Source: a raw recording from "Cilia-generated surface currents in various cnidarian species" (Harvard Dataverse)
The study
The authors filmed live cnidarians of many groups (corals, anemones, octocorals, hydrozoans, jellyfish and others) after applying a concentrated suspension of fluorescent beads, to trace any water movement along the body surface. There are usually three specimens or colonies per species, with no recorded treatments or controls.

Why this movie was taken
It is one of three colony recordings of this colonial stony coral, whose polyps sit in tubular skeletal cups, made as part of the survey across species. Beads of 63-75 µm are the bright dots or clumps, and discs when out of focus. Cilia are not labelled and no tissue stain is recorded; tints depend on the red fluorescence lighting. Time of bead application and orientation of the animal are not recorded. Magnified colour-camera video, about 10 µm/pixel (inferred from the authors' tracking calibration); 300 frames, 0.1335 s apart, 0.0 to 39.9 s of a 76 s video, one frame in 4 kept, shrunk 1.5x and cropped. Beads can also move by sinking, leftover flow or the animal's own movements, and can stick in mucus; whole-view shifts and focus or brightness changes can come from the camera or operator.

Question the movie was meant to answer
Do beads move along the coral's surface, and if so where, in which direction and how fast?

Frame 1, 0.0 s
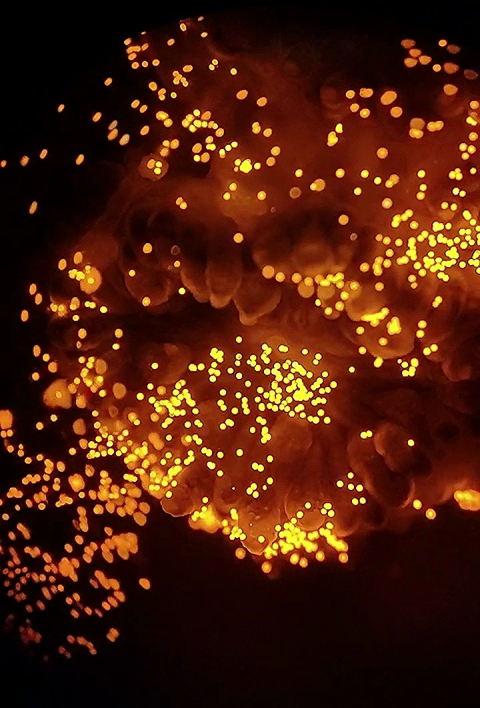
The coral is a colony of polyps, each sitting in its own skeletal cup. Each polyp carries a ring of tentacles around an oral disc with a central mouth, and its tissue is two epithelia separated by mesoglea. In other stony corals, many outer epidermal cells carry a single motile cilium and neighbouring gland cells secrete mucus. The coordinated beat drives water and mucus along the surface, clearing sediment, carrying food and thinning the stagnant layer that limits gas exchange. The 63-75 µm beads will test whether such transport exists here. They are far larger than a cilium is long, so they report bulk flow or mucus carriage, not individual beats.

The polyp tissue forms dim, rounded, overlapping lobes, probably partly contracted tentacles or folds of the polyp wall; I cannot confirm a mouth. Beads are already spread unevenly over it, with dense patches on the broad surfaces and clumps along the lower tissue margin, while other areas are nearly bare. Mucus binding, ciliary gathering or simple settling into hollows could each produce this pattern. Blurred beads beyond the margin lie at another depth, perhaps in the water or on something below. A single frame cannot show whether the cilia are moving anything.

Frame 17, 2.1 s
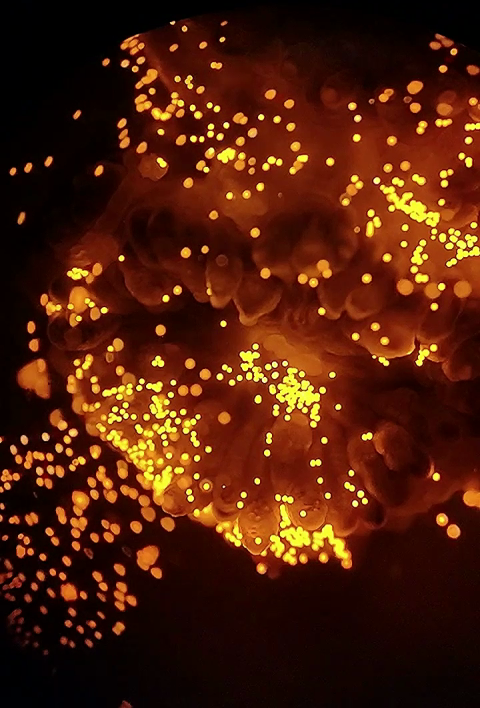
The coral's surface now shows directed bead transport, probably driven at least partly by epidermal cilia. The tentacles hold nearly the same outline and position, so gross tissue movement explains little of it. Around one polyp, beads travel away from the central area toward opposite sides at once. Over the lower tentacles they run from near the base toward the tips and the crowded margin, starting slowly and reaching roughly 0.5 mm/s midway. Between the central patch and the side lobe, others sweep out onto that lobe at up to 0.4 mm/s. On the opposite tentacle row a whole group crosses onto the upper surface at about 0.2-0.4 mm/s and gathers there into a line. The central patch slides off a pale mound and tightens.

Opposite directions around one centre argue strongly against settling or a single drift, though leftover flow may contribute. In black corals, water close to the ciliated surface averages about 0.3 mm/s, and flow extends from the mouth area toward the tentacles (PMC13319206). Some beads over the lobes are broad discs, so they lie at another depth, probably above the tissue. Beads beyond the margin also drift, in differing directions, so the surrounding water is moving too.

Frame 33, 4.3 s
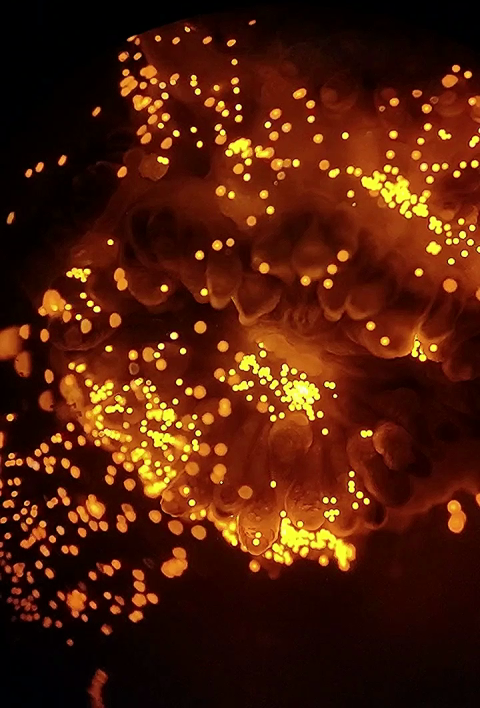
The coral keeps carrying beads along separate surface routes, as would be expected if differently oriented ciliated areas, rather than one overall current, set the flow. On the lower tentacles, the earlier beads reach the crowded tips and slow to about 0.1 mm/s there. A few more leave the central patch's edge, creep at first and pass roughly 0.5 mm/s midway, so the patch still feeds this tract, only thinly. The rest of the patch hardly advances and packs more tightly. Its beads may be bound in mucus, held in a hollow, or caught where currents converge.

On the opposite tentacle row, stragglers still cross onto the upper surface at about 0.2-0.4 mm/s, and the line there shortens into a denser band. These opposing paths further weaken simple settling or whole-colony movement as the sole cause.

The side lobe carries beads in two directions. Some sharp ones move outward along its edge at up to 0.3 mm/s, while softer discs drift inward at about 0.1 mm/s, as the water off the colony does. Two layers of flow would explain this. The tentacle tips stay nearly in place, and the marginal clump stays attached, probably by mucus.

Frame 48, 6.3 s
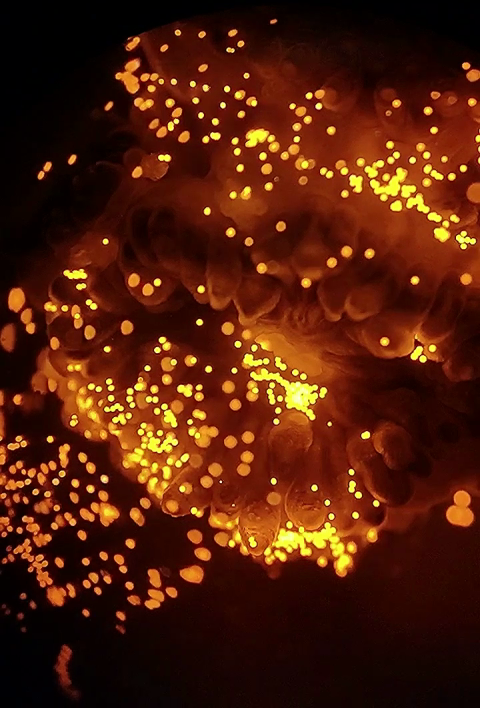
The coral still runs a surface route beneath a separately moving layer of water. On the lower tentacles, sharp single beads travel from near the central cluster toward the crowded tips at roughly 0.5 mm/s and slow to about 0.1 mm/s on arrival. The cluster itself stays put while stray beads join its narrow tail, as expected if mucus or converging currents hold most beads and release a few.

The broad-disc beads over the tentacles drift sideways together, away from the bead-covered side lobe, at about 0.1 mm/s. They cross the tip-directed route, and the tentacles scarcely move, which supports their being suspended above the tissue. Ciliary pumping or leftover flow could drive this layer.

A blurred clump over one side tentacle moves the other way, past the margin into open water, perhaps shed in mucus. Off the colony, beads nearer the tissue and those farther out both drift toward the colony, the farther ones faster, at about 0.15 mm/s. One broad stream, rather than an eddy, is therefore bringing beads to the side lobe.

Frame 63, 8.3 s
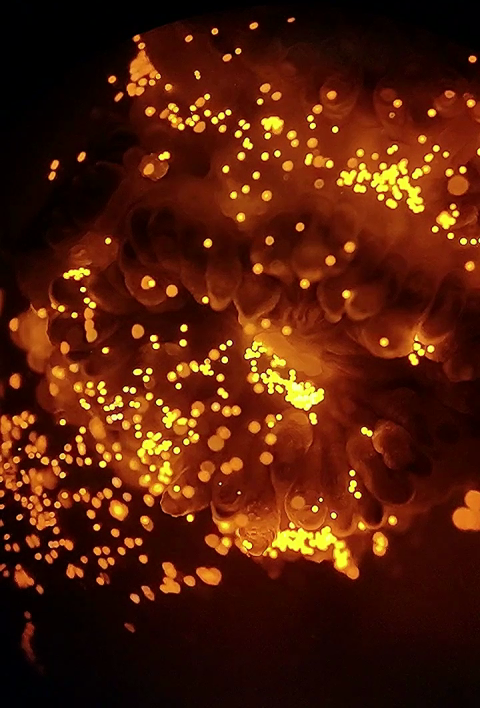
The coral's side lobe now shows two opposed bead movements in one place. Many beads on its inner part drift toward the central cluster at about 0.1 mm/s, and some draw out into an arc reaching toward the cluster's tail. The suspended discs above and the stream off the colony move broadly the same way at similar speed, so overlying water probably carries these beads. At the lobe's edge, other sharply focused beads travel outward at up to 0.2 mm/s, and a few of those drifting in stop short of the cluster and turn back. The outline of the lobe barely changes, so bending explains neither movement. An outward ciliary flow close to the tissue, beneath inward-moving water, would produce both.

The tentacle route persists: a single bead passes from just beyond the cluster toward the tips at about 0.5 mm/s, while the cluster stays put, as a trap or a meeting point of currents would.

On the upper surface, the long band compacts as its trailing end moves inward, and the smaller patch moves slightly toward it, suggesting convergence.

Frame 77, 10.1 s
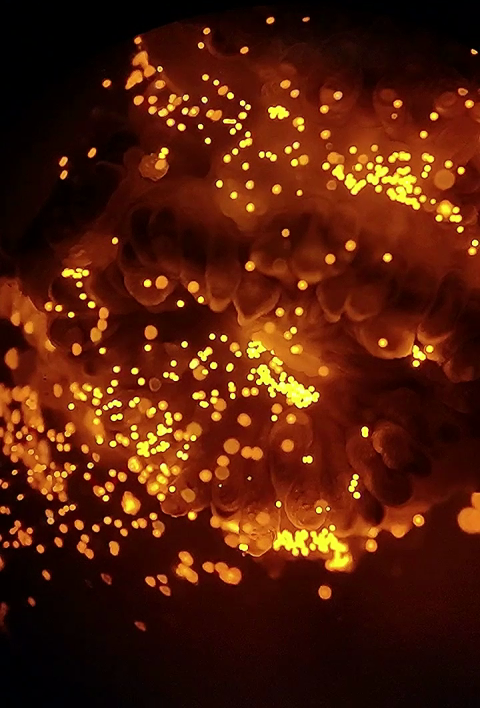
The coral now appears to take beads through both ends of the tentacle route, entry beside the central cluster and exit at the tips. Two touching beads linger at the cluster's edge, then speed up toward the tip, reaching roughly 0.5 mm/s while the tentacle barely moves. That slow start fits a mucus hold giving way, or beads leaving slack water for a faster ciliary tract. At the tips, a rounded bead emerges beside the crowded clump and moves into open water at about 0.2-0.3 mm/s, the first clear hint that this margin can release particles. It could instead have come from beneath the clump.

On the side lobe, most of the dense patch stays where it is. Beads along its inner side still drift toward the cluster's tail, in step with the discs above and the stream off the lower margin, at roughly 0.1-0.2 mm/s. A few sharp beads at its edge run outward against that drift at up to about 0.25 mm/s, which the broad water movement cannot explain. The crosswise tentacle route is equally hard to explain that way.

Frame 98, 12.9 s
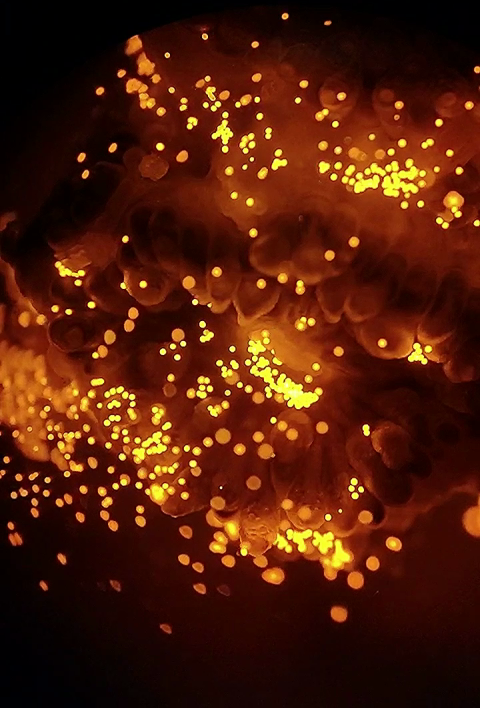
The coral's upper surface now brings beads together against the surrounding drift, my strongest evidence yet for locally driven surface flow there. A tight bead group creeps at first, then speeds up to about 0.3 mm/s toward the outer margin and meets looser beads, which gather into knots. Off-colony beads and the discs over the lower tentacles drift broadly the other way at roughly 0.1 mm/s, and the tissue here barely moves. Opposing ciliary tracts could make this meeting zone; a small eddy just above the tissue remains possible.

On the lower tentacle, the bead pair completes the route and joins the crowded tip, leaving the tract nearly empty. Another rounded bead appears just beyond that clump, again suggesting release, though one from beneath would look alike.

Over the side lobe, several beads that had drifted in turn short of the central cluster and head back outward in sharp focus at about 0.2-0.3 mm/s. They have probably entered the near-tissue flow. At the far side, beads drifting in with the off-colony stream crowd into a packed, blurred sheet behind the dark edges of the tentacles. It is probably a bead cloud deeper in the water, not part of the coral.

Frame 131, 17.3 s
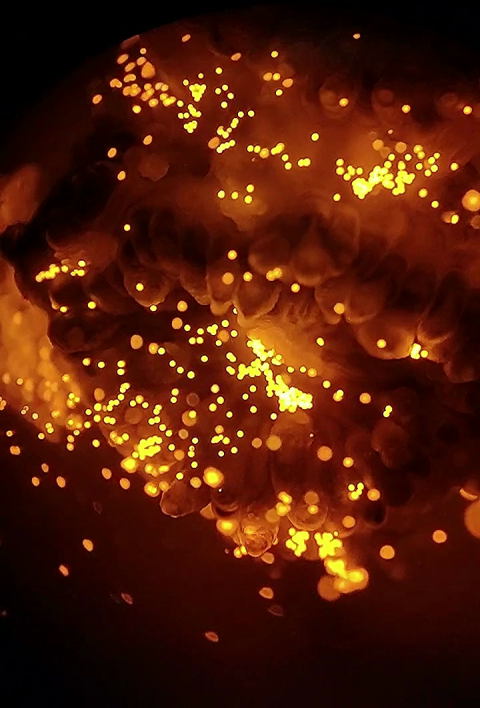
The coral's side lobe keeps most of its dense patch while beads spread into the gap before the central cluster. The spreading beads move at perhaps 0.1-0.2 mm/s and, instead of keeping their small touching groups, separate, so mucus held them only weakly. The water off the colony drifts the same way at about 0.1 mm/s and probably carries them. It brings far fewer new beads now, because the stream beyond the margin is nearly used up. Among the spreading beads, several turn short of the cluster and go back outward at about 0.1 mm/s, in the opposite sense to that water.

More evidence for local drive comes from a small side tentacle: its beads rest at first, then string outward against the drift at under 0.1 mm/s. Upper-surface beads also continue outward, leaving a sparse chain behind them. The central cluster still stays put, consistent with a trap.

At the lower tips, the crowded beads split into separate clumps. One disc outside returns and gathers into a blurred mass while another moves away, so a bead leaving the tips does not always escape. The far-side sheet loses its grain and blurs to a smooth glow behind the tentacles, as a receding or defocusing bead cloud would.

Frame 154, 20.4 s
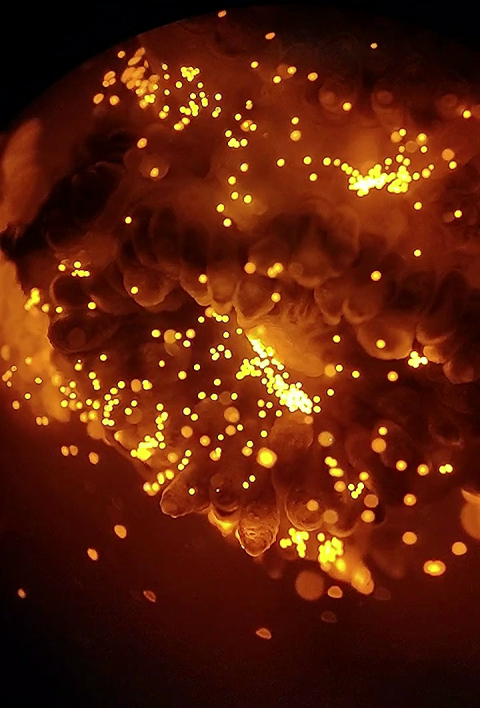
The coral carries beads outward from the central cluster's surroundings across tentacles on more than one side. A sharply focused pair crosses the tentacles beyond the cluster at about 0.3 mm/s. Two single beads pass from the opposite tentacle row onto the upper surface, quickly at first and then under 0.2 mm/s. Between the cluster and the side lobe, beads that had drifted inward turn and start down the tentacles, one reaching nearly 0.4 mm/s. The cluster lies among these rows beside a pale, finely ridged mound, so it probably sits on an oral disc, with cilia sweeping outward, though I still see no open mouth.

On the upper surface, beads peel from the inner patch into a chain heading toward the outer margin, against the drift of beads beyond the colony, again favouring local drive.

At the lower tips, a blurred bead group breaks from the marginal mass and leaves at about 0.2 mm/s with the outside water: clearer release than before, perhaps as mucus gives way. Above the tentacles, a three-bead row moves sideways and away from the tips, keeping together, probably in the overlying water and perhaps joined by mucus.

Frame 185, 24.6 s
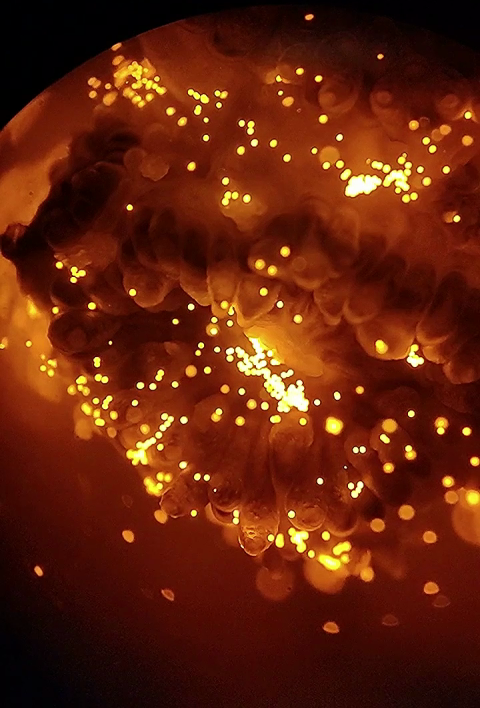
The coral sends a burst of beads outward along its tentacles while the water above takes a crosswise path, so at least two flow layers persist. About ten sharp beads from the side-lobe gap and the cluster's edge fan out over several lower tentacles together. Some had just drifted inward, so they probably sank into an outward near-tissue flow. The fastest cover the middle at roughly 0.6-0.7 mm/s, then slow to about 0.25 mm/s or less near the tips. The tentacles barely shift. Cilia could drive the middle stretch, with flow weakening or mucus dragging where beads crowd. Above them, a blurred clump glides steadily across at about 0.2 mm/s. The bead row beside it turns as it travels, as a joined, suspended chain would in sheared water.

The central cluster may also gain some gap beads, consistent with a trap or meeting point of currents, but the gap and side lobe thin mainly as beads go outward.

On the upper surface, the chain continues outward at about 0.15 mm/s and its leading beads join the far-side patch, so this route now has a visible collecting site. Outside the lower tips, one large disc moves opposite to its neighbours, so an eddy there remains possible.

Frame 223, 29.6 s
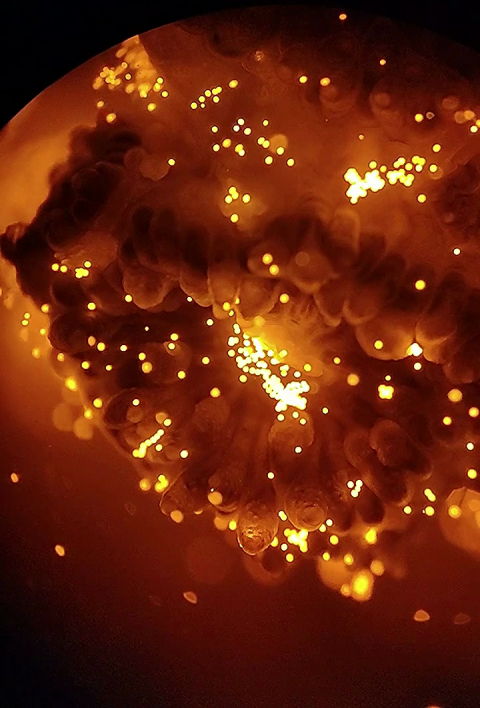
The coral clears its side lobe while still sweeping beads outward over its other tentacles. The lobe loses about half its beads, which uncovers short tentacles there. Sharp beads near it head outward at about 0.1-0.2 mm/s, and hardly any new ones drift in. On a neighbouring tentacle row a pair first drifts crosswise at about 0.1 mm/s, then turns toward the tips and speeds up to nearly 0.5 mm/s, as if it had entered a faster ciliary tract near the tissue. Other beads leave the edge of the central cluster, pass about 0.5-0.7 mm/s midway down the lower tentacles and slow to 0.15 mm/s or less near the tips, so slowing there recurs. Three beads nearby never move, probably held by mucus. The clump above slows and sharpens, perhaps sinking into slacker water.

At the margin, the crowded mass splits: one part slides outward at up to 0.3 mm/s and stalls, while the other shifts sideways. Mucus could be yielding, or deeper tentacle tips moving.

On the upper surface, the last beads shed from the inner patch join the outward chain, which leaves a gap behind it, at about 0.13 mm/s, still against the off-colony drift.

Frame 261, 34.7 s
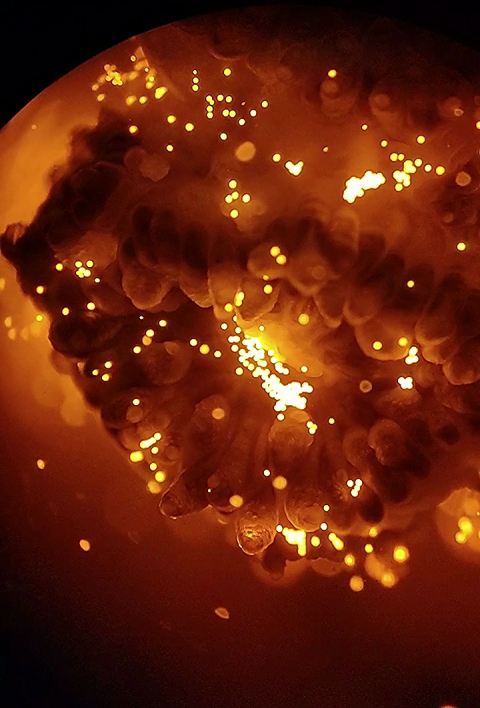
The coral's upper surface sheds another bead group from its inner patch into the outward route. The group creeps off the patch's edge at under 0.1 mm/s for a few seconds, then speeds up to about 0.3 mm/s, while the remaining beads pack tighter. The earlier chain continues outward at about 0.14 mm/s, still against the off-colony drift. The slow start probably reflects mucus yielding before the group enters a ciliary tract.

One lower tentacle shows the whole route in a single bead: under 0.2 mm/s beside the central cluster, nearly 0.5 mm/s midway, then about 0.1 mm/s at the tip. A second bead starts along the same path, so this profile belongs to the surface route rather than to a passing eddy. Nearby beads stay put, showing that adhesion can override flow.

At the margin, the blurred mass thins and separates into single beads and soft glows cut off by the tentacle edges. These glows are probably bead clumps lying deeper, far out of focus, so depth as well as release may change what is seen there.

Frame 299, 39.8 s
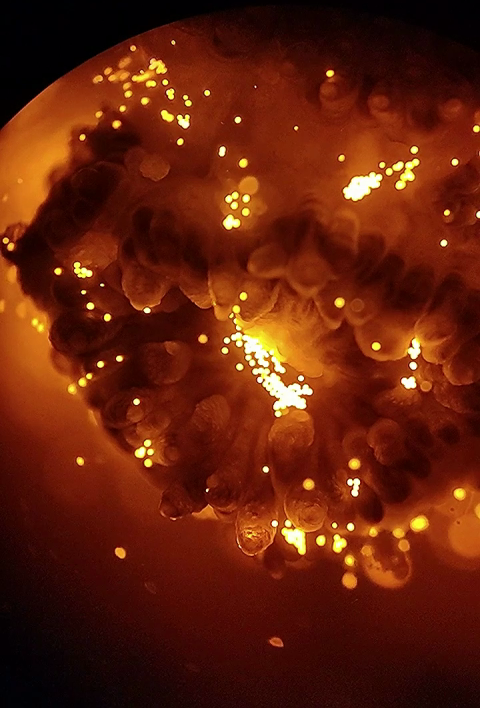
The coral's outward sweep over the tentacles runs straight into the transport route on its upper surface, and one pair shows the join. The pair barely moves at first on the upper tentacle row, crosses onto the upper surface at about 0.4 mm/s, then turns toward the outer margin behind the group shed earlier. That group travels at about 0.3 mm/s, slows to roughly 0.2 and merges with the chain's trailing beads. The turn suggests that differently oriented ciliary tracts meet there, though a near-surface eddy could also bend the path.

A small clump leaves the central cluster's edge slowly, speeds up to about 0.4 mm/s across the same row, then slows beside a stationary bead group, probably held by mucus or slack water. The few beads left on the side lobe all keep still or move outward. With no beads left drifting in from the water, only the near-tissue direction remains there.

Above the lower tentacles, discs still glide crosswise at about 0.15 mm/s while the tentacles hold position, so separate water flow persists. The evidence favours ciliary surface transport, without showing the cilia themselves.

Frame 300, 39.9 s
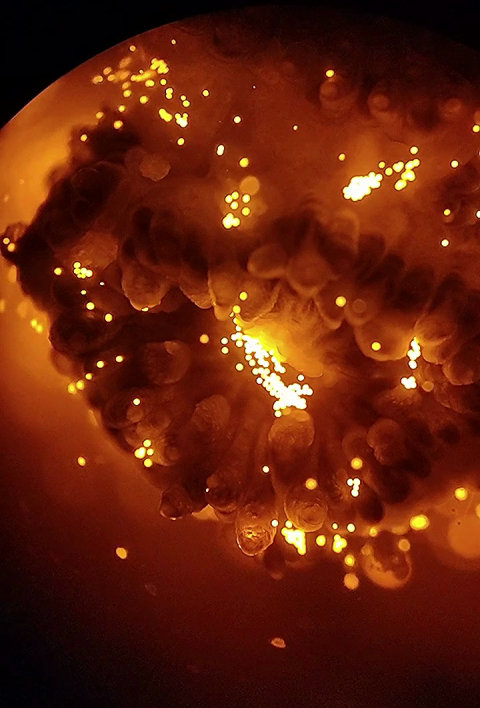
The coral shows no new event in this 0.13 s step, and its two flow systems simply continue. Two discs over the lower tentacles shift about 0.02-0.03 mm crosswise, matching their earlier glide of roughly 0.15 mm/s, while the tentacles and the attached bead group beside them hold still. Beads off the colony shift slightly the same way. On the upper surface, the pair and the chain's trailing beads edge toward the outer margin, opposite to that drift, although such small steps count only because they extend earlier paths.

The central cluster stays put, as expected of beads held by mucus or caught in slack or converging flow. Over the whole recording, repeated outward routes on opposite sides of nearly motionless tissue make ciliary transport the best explanation for much of the surface movement. Near-surface eddies and leftover flow remain possible contributors, and this movie cannot show the cilia or the mucus directly.

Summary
The coral appears to sweep particles outward over its tentacles, beneath a separately moving layer of water. In other corals, ciliated epidermis and mucus do this work; here neither is visible. From the first 2 s, beads left the central disc in opposing directions: down the lower tentacles to their tips, out over the side lobe, and across the upper tentacle row onto the upper surface, while the tissue barely moved. The rest packed into a cluster beside a ridged mound, probably around the mouth. It held from 4.3 to 39.9 s while shedding a few beads. A stream from off the colony brought beads inward over the side lobe until about 20 s; many turned short of the cluster and went back out. The lobe kept most of its beads at 17.3 s but was largely bare by 29.6 s. The upper surface, perhaps body wall or a neighbouring polyp's disc, compacted its beads and sent chains toward the outer margin (12.9-39.8 s). Crowded tentacle tips held clumps that split and partly left (17.3-29.6 s). By 39.9 s much of the tentacle crown was nearly bare.

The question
Yes, beads move along this coral's surface, but the movie only partly shows what drives them. On the lower tentacles they go from near the oral disc to the tips, peaking at about 0.5-0.7 mm/s and slower at both ends. Across the upper row they go the opposite way, at 0.2-0.4 mm/s, onto the upper surface, then outward at about 0.13-0.3 mm/s against the off-colony drift. On the side lobe, sharp beads go outward at 0.1-0.4 mm/s throughout, while others drift inward at about 0.1 mm/s with the water. Opposite routes on still tissue favour cilia over settling or one current. Similar speeds, averaging about 0.3 mm/s, occur near ciliated black-coral surfaces (PMC13319206). In this survey's two other colonies, most beads moving over the disc and tentacles also go outward. Discs gliding crosswise above show that water flow contributes. Speeds rest on an inferred scale.

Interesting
1. The oral disc retains a cluster while its surroundings clear, and the other two colonies keep one beside a pale mound too. It could be a mucus-bound mass, or beads in slack or converging flow. I am confident of the retention, not of its cause. Staining mucus and offering food particles alongside inert beads, with a longer recording, would show whether the cluster is swallowed or cleared.

2. Single beads on the tentacles run slow, fast, then slow, from the first seconds to 39.8 s. Ciliary density or beat could vary along the tentacle, or mucus could drag at base and tip. I am fairly sure the pattern recurs. Tracking many beads, imaging cilia at high speed, and repeating after mucolytic treatment would separate these.

3. Dozens of beads drift in over the side lobe, turn, and go back out (about 2.5-30 s). Outward-moving beads are in sharper focus than inward ones, so the two flows probably lie at different depths: water moving in above, a ciliary layer moving out below. In Porites and black corals, cilia drive vortices over the surface (PMC7200650, PMC13319206). Beat reversal is not needed, because inward travel fades as the drifting supply runs out. Whether the coral draws that water in or it is leftover flow is open. Filming from the side, with cilia active and arrested, would test it.

